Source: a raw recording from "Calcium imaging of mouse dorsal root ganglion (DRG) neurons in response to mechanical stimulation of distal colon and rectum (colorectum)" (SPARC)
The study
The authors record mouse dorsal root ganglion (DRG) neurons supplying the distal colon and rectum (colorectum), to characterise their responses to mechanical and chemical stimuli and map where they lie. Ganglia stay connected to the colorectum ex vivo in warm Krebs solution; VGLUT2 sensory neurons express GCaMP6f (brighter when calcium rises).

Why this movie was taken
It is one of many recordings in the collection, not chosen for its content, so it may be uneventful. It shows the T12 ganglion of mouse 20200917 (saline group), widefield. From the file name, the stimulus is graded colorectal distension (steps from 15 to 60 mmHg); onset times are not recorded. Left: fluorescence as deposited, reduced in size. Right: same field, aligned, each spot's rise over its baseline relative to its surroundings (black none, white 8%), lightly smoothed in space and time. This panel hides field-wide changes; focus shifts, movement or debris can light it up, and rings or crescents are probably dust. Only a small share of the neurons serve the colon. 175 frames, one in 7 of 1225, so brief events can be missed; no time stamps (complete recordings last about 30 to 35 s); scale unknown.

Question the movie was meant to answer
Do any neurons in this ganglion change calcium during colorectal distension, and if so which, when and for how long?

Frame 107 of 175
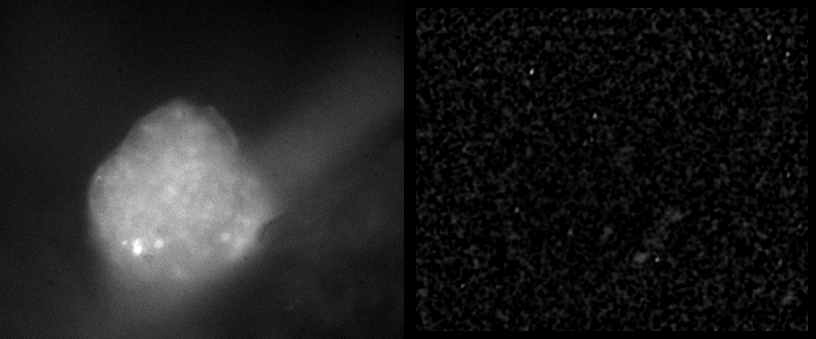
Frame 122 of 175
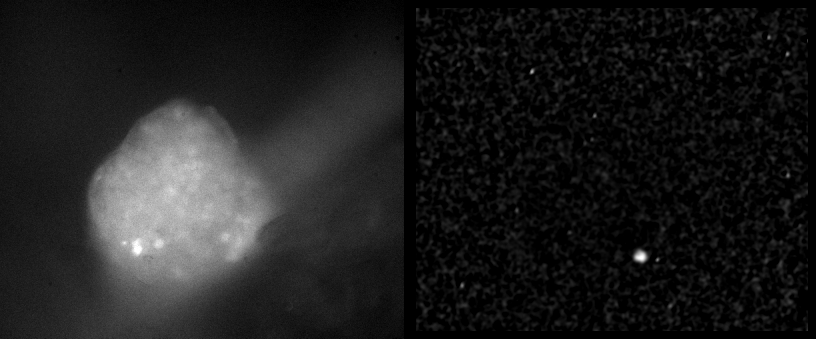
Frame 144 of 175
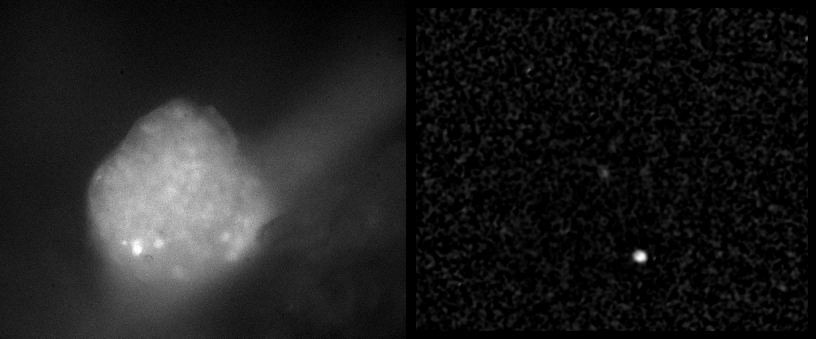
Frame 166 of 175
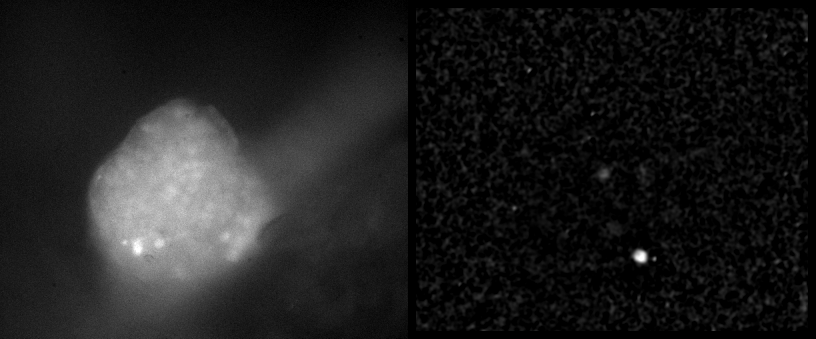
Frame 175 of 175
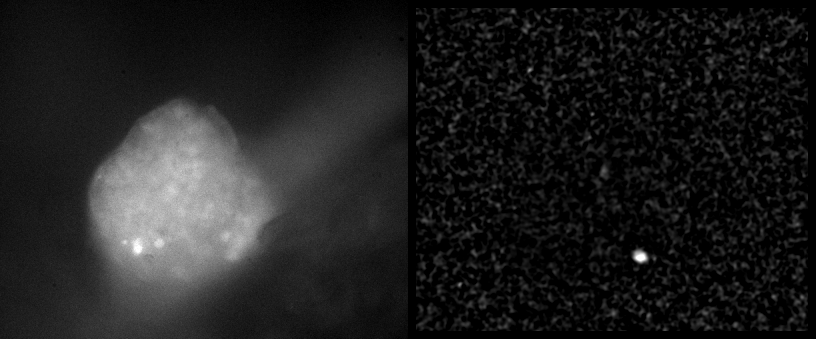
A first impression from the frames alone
One soma stays calcium-loaded for about 10 s, well past the apparent release of the strongest stretch. Seen: the soma brightens after the largest ganglion shift, passes the display ceiling by about frame 122 and stays there to frame 175. The notes measured 11 to 13% in the unclipped fluorescence. The ganglion slides back at about frame 130 and the signal hardly changes. Established: GCaMP6f follows soma calcium, which falls once spiking stops; the inner and third neurons here dimmed within about 2 s. Inference: this cell is probably still firing after the stretch ends (afterdischarge), or it has entered a self-sustaining or spontaneous tonic state. A calcium store or clearance difference in this cell could also hold the plateau. Persistent discharge after noxious-range stretch in a saline-group colonic afferent would be relevant to sensitisation.

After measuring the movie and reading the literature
One neuron stays lit after the stretch ends
In one recording, one of eight active sensory neurons brightened during what looks like the strongest of four gut-stretch steps and stayed bright for several seconds after the stretch apparently ended, but whether the stretch caused this, or the cell was really still firing, was not tested.

Untested first: no pressure trace, spike record, nerve block or unstimulated recording exists for this cell, and the one same-ganglion repeat, at another focal plane, shows no plateau in this soma (0 of 1). Cause and mechanism are therefore inference.

What is seen is solid. One of eight active cells in the movie, at the nerve-side margin, is flat for 90 frames, rises briefly to 2.6%, falls back, then climbs from frame 106 to 14% at 129-130 and stays near 11-13% to the last frame without decay. It is a compact soma-sized disc, and 575 control positions scatter by 0.31%.

The end of the stretch is read from movement. The deposited frames appear already registered to the tissue, so dust on the optics carries the displacement. It shows four holds, the last and largest at about frames 106-129, with release at 130. Release near frame 130 was readable in 4 of 5 distension movies, as expected of program-controlled valves. The 45 frames left last about 9.5 s if holds are 5 s, but about 6 s at the published 50 frames per second. Displacement recovers gradually and does not reach its starting position, though it passes the between-step position by frame 147.

Neighbouring cells fade with time constants of 3-13 frames, and this cell cleared smaller loads quickly, so slow indicator decay is unlikely. Continued firing is the simplest reading. The absence of ripple fits firing too fast to resolve, above about 4 Hz, but equally a plateau without spikes.

Afterdischarge is one option among several. For it: onset with the strongest step, and a different soma in Lyr1, 1 of 5 traced, that peaks ten frames after release. Against it: no other cell starts with that step, most respond in one step without grading, two were fading before the first step, and one clean cell of four in a shear movie switches to a flat plateau without distension.

Could processing have made it? The right panel clips at 8%, so all values come from the left panel. Keeping one frame in seven can hide ripple and brief events but cannot create a lasting rise; widefield light from other depths dilutes its size. The file's end cuts off the plateau, so its true length is unknown.

The nearest paper opened, PMC6971316, reports whole splanchnic nerve discharge returning to baseline after distension. What is left as new is a single cell in a single trial that does not. Repeats at one plane with a pressure trace, and nerve block after release, would decide it.

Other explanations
1. Tonic or spontaneous bout coinciding with step 4, about 38%. For: in the T12 shear movie of another saline mouse, 1 clean cell of 4, (231,126), jumps near frame 123 and holds 4.6 +/- 0.27% to the end, with the tissue still. In the main movie (195,172) is still rising after release. Against: onset with the largest step. The shear flow may itself have been on, so this is not an unstimulated control. A second shear cell, (293,149), also holds a plateau, but its rise overlaps the tissue movement near frame 50, where a comparison spot shifts by about 2%, so I do not count it.

2. Soma calcium plateau without spikes (store, mitochondrial or clearance difference), about 20%. For: no ripple, no decay. Against: fast clearance earlier in the same cell at lower loads, which does not test high-load buffering.

3. Pressure or wall tension not fully relieved, or a contraction after release, about 13%. For: gradual recovery over 131-146 and no full return to the starting position; nifedipine listed in the 2019 Krebs solutions but not in the 2021 ones. Against: the soma does not follow the displacement, and by 147-175 the tissue is past its between-step position.

4. Movement, focus, dust or clipping, about 2%. Against: compact soma-sized disc, unclipped, flat across tissue positions, controls flat.

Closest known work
Nearest: PMC6971316 (opened, passages). Mouse lumbar splanchnic nerve discharge returns to baseline after 80 mmHg phasic distension ends. Same organ and a thoracolumbar pathway; opposite average behaviour. What is left as new is one soma whose calcium does not return in the recorded time.

PMC5754853 (opened, passages): human gut muscular afferents are often spontaneously active, 17 of 21 units, mean 4.1 spikes/s. Known ongoing activity; supports the tonic rival; different species and method.

PMC7991386 (opened): same mouse line, preparation and stepped distension; no activity after release in the text read.

PMC6513768 (opened in part): same group, lumbosacral DRG. Fluorescence usually returns to baseline in 1-2 s; above 4 Hz spikes blur into a raised level; amplitude varies with calcium storage and buffering. A word search found no response outlasting distension.

PMC3791392 (opened, passages): maintained calcium discharge in mouse colon afferent endings while stretch is held; here the stretch appears released.

PMC6288476 (opened, one passage): splanchnic muscular afferents are relatively rare and adapt faster than pelvic ones to maintained distension.

PMC4745182 and PMC3906996: search results only, not opened. I did not open a paper on afterdischarge in colonic afferents.

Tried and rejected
- Ganglion motion in the displayed frames as stimulus clock: rejected; the stack appears registered, so dust motion was used.
- Motion, focus or clipping artefact: rejected.
- Passive indicator decay after step 4: unlikely, judged from other cells' fades.
- Same soma in Lyr1: 0.73 +/- 0.39% during step 4, -0.05 +/- 0.47% at 150-175. If the step-4 value is this cell blurred, a plateau scaled alike would be about 1% and is absent: a measurement against a repeat. Static bright cells keep most of their contrast in both movies, but lie elsewhere.
- Two zymosan distension movies (same mouse date): no comparable soma plateau. T12: peaks of 1.4% at most. L1: weak late rises of about 1%, in a movie with linear edge-like signal; not trusted.
- T13 saline distension: transients return to baseline, one cell rises only in the last frames; step timing not readable.
- Shear movie (293,149): plateau not counted, its rise overlaps movement.
- First pass on the two vertically stacked movies used the wrong panel split, redone. A check failed.

